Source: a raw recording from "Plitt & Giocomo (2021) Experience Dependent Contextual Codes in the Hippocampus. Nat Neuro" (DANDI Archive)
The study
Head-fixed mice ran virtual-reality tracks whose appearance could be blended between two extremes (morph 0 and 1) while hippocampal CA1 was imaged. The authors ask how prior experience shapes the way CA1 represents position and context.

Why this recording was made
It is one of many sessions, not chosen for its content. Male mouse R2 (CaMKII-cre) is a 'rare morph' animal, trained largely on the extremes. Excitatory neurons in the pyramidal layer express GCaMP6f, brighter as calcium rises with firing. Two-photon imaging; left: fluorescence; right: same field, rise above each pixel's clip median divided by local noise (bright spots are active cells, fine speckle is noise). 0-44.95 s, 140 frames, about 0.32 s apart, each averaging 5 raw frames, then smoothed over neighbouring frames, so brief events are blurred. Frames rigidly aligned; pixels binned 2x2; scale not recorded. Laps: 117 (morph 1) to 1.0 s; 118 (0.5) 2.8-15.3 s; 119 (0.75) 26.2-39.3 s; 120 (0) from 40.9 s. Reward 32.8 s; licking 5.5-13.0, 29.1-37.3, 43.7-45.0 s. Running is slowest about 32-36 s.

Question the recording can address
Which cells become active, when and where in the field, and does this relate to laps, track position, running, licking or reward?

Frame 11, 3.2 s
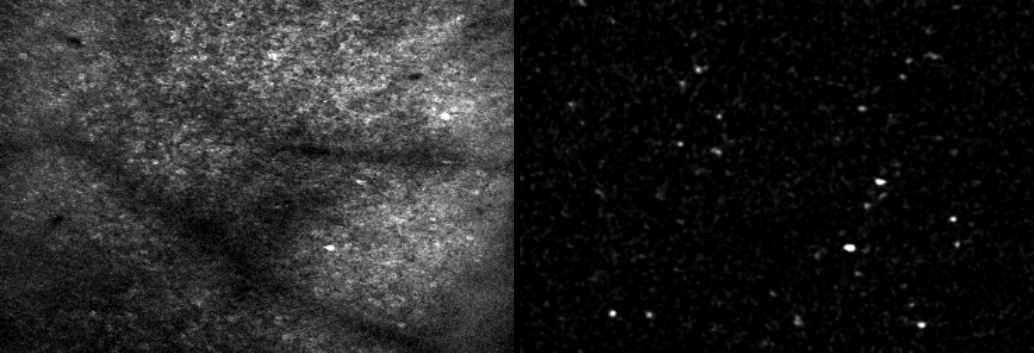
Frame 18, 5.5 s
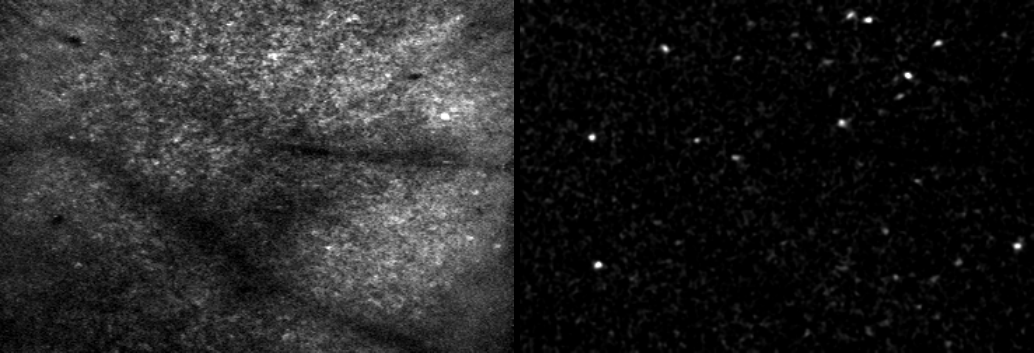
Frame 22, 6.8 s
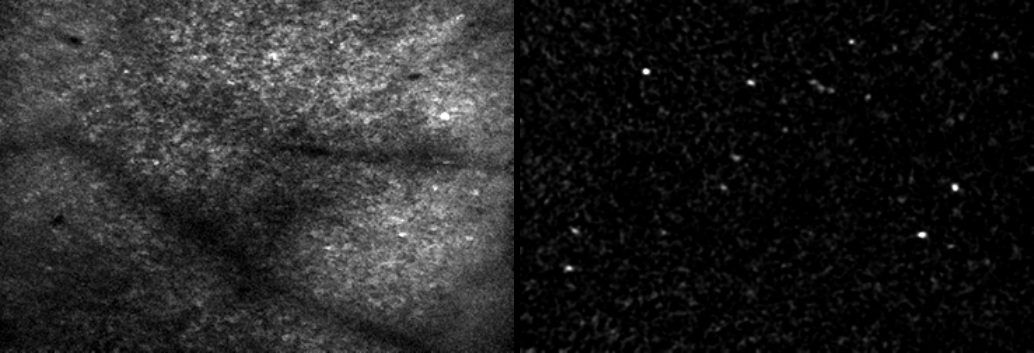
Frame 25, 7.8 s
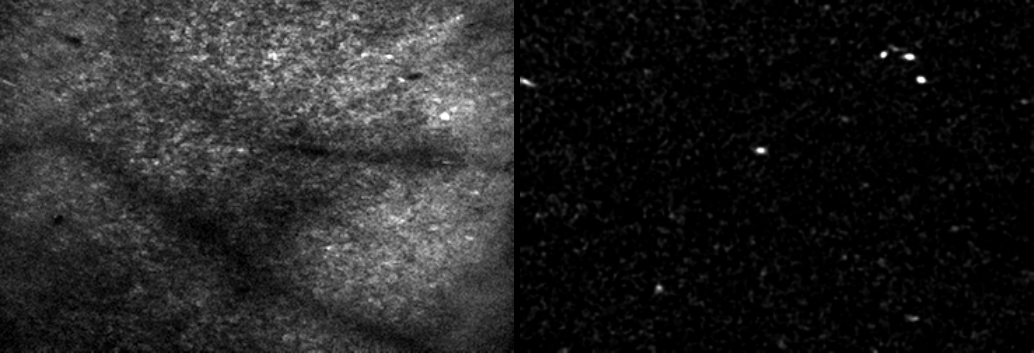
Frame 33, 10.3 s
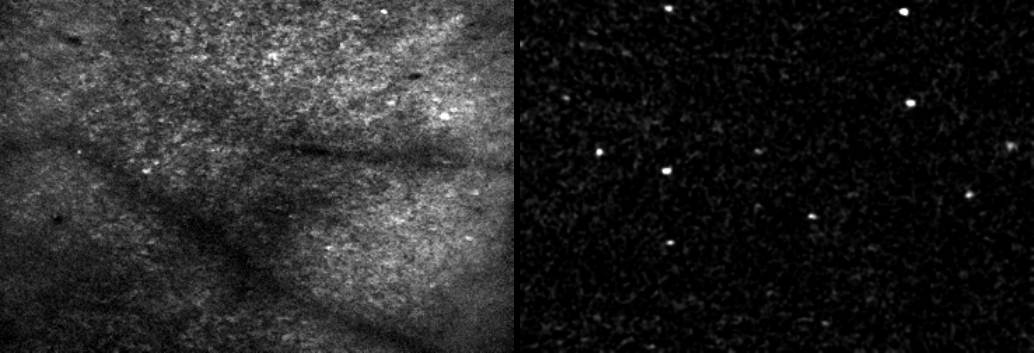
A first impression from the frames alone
Two dim-region cells recur in order just after laps end. Seen: the lower cell is strong at about 1.9-2.3 s, weak at 16.8-17.5 s and strong at 40.4-41.1 s, one to two seconds after each of three laps ended. The upper cell precedes it at 16.5 s and 39.5-40.1 s, but is not evident after lap 117 and fires again on lap 120. The mouse runs without a track or licking in these gaps, and the next lap follows soon in only two of the three. Inference: a short internally timed or distance-based sequence may restart at track offset, across morphs 1, 0.5 and 0.75. Caution: the weak spot near the lower cell at 0.0-1.0 s looks slightly displaced from the post-lap cell, so it may be a neighbour. In that case the recurring cell may start only after the track ends.

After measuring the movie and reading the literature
Two hippocampal cells fire in order after laps
In one mouse, two brain cells lit up one after the other within two seconds of the end of all three virtual laps in a 45 s clip, and the later cell did so after two of three laps in another recording of that mouse; what triggers them is untested.

First, what is missing: alignment over whole sessions, a log of the screen in the gap, raw-rate speed and unsmoothed traces were not available. Everything below rests on six lap ends in two 45 s clips of one mouse.

When this mouse finished a virtual lap it kept running through a gap. In the main clip the lower cell responded after 3 of 3 laps, peaking 1.45-1.59 s after the end, and the upper cell led it each time, including a weak response after lap 117 that the first reader missed. After lap 118 the two peaks differ by one frame only. The early spot beside the lower cell is about 4 pixels away and is probably a separate end-of-track cell.

The second session of the same mouse was not used to choose the cells. The lower-cell site fires after 2 of 3 lap ends there and is silent after the third; the upper-cell site is silent, so the order is seen in 3 of 6. Population similarity after lap ends recurs within each session, and across them, without the named cells, but not between laps 118 and 119. In the first two seconds, R4 and F3 show no recurrence and F2 is marginal; F3 reaches p 0.022 in the following two seconds, uncorrected. The claim is limited to one mouse.

What drives the lower cell is untested. Over its five events the lag from lap end varies by 12% and distance run by 28%, favouring time; the upper cell favours distance. Three events come just before the next lap. Two do not (9.2 and 1.1 s before), which speaks against anticipation, but they are the weakest. Responses tend to be stronger in faster gaps, not significantly (rho 0.66, p 0.16). Reward cannot be judged. A visual response to the screen change remains open.

Processing: five-frame averaging and 1-2-1 smoothing blur timing by about a frame or more and could shift apparent onset before the real one, but should not create separate peaks at stable sites; these also appear in the left panel, below its display maximum. No repeated frames were found. Baseline is the clip median, and the excerpt limits the number of laps. The main-clip cells were picked after seeing the movie, and out-of-focus light from a cell at another depth cannot be excluded.

The phenomenon is of a known kind: the same laboratory examined activity throughout the between-lap teleport (PMC12229899). What is left is a near-constant lag in one cell over five events. The source paper could not be opened.

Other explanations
Percentages are for what drives the lower cell; the first two are versions of the lap-end account.
1. Delayed response to track offset or the between-lap screen (about 30%): fits the near-constant lag; no screen log, untested.
2. Elapsed time or distance code running on past the track (about 35%): lower cell favours time, upper cell distance.
3. Next-lap onset or anticipation (about 15%): 3 of 5 events lie only 0.10-0.24 s before the next lap. Against it, the other two lie 9.23 and 1.08 s before it. These are the two weakest events (5.5 and 7.6 SD), so it is disfavoured, not excluded.
4. Speed (alone about 5%): silent at 52-59 cm/s at 20-26 s (metadata). As a gain: peak versus 0-2 s mean speed Spearman 0.66, p 0.16, n 6; the silent lap end had 58 cm/s, like the strongest event (59).
5. Reward history as a modulator, not exclusive of the above: the one lap known to lack reward (118) was weakest, but it was slower too, and the cell was silent after rewarded lap 31. No claim possible.
6. Chance or processing artefact (about 5%).
The remainder (about 10%) is unassigned.

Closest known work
Nearest: PMC12229899 (passages opened), Sosa, Plitt & Giocomo 2025, same laboratory: CA1 two-photon, 450 cm VR track, grey teleport zone of about 50 cm plus jitter up to 10 s; activity examined throughout it; reward-relative sequences extend sparsely into it. Same: CA1 cells active in sequence between laps. Different: organised relative to moved hidden rewards. Left as new, only from the passages I read: near-constant lag from lap end for one cell over 5 events, in short gaps and one long gap, and its recurrence in a second session.
PMC11964937 (passages opened), Sun et al. 2025: activity in a 2 s dark teleport closes a ring-shaped CA1 trajectory between laps. Different: fixed gap, other task.
PMC10712950 (passages opened): rat hippocampal time and distance cells from treadmill start. Different: treadmill in a maze, no lap end.

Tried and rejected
Early spot and lower cell as one: unlikely, centroids about 4 px apart. Two isolated cells only: the population pattern recurs without them overall, not for 118/119. Next-lap anticipation: disfavoured by 2 of 5 events, not excluded. Plain speed coding: not sufficient. Speed gain: not significant. Time versus distance: split between cells. Reward gating: not supported. Generality across mice: not found in the first 2 s in R4 or F3, marginal in F2. Could not be run: whole-session alignment, screen log, raw-rate speed, unsmoothed traces. Searches: checks.

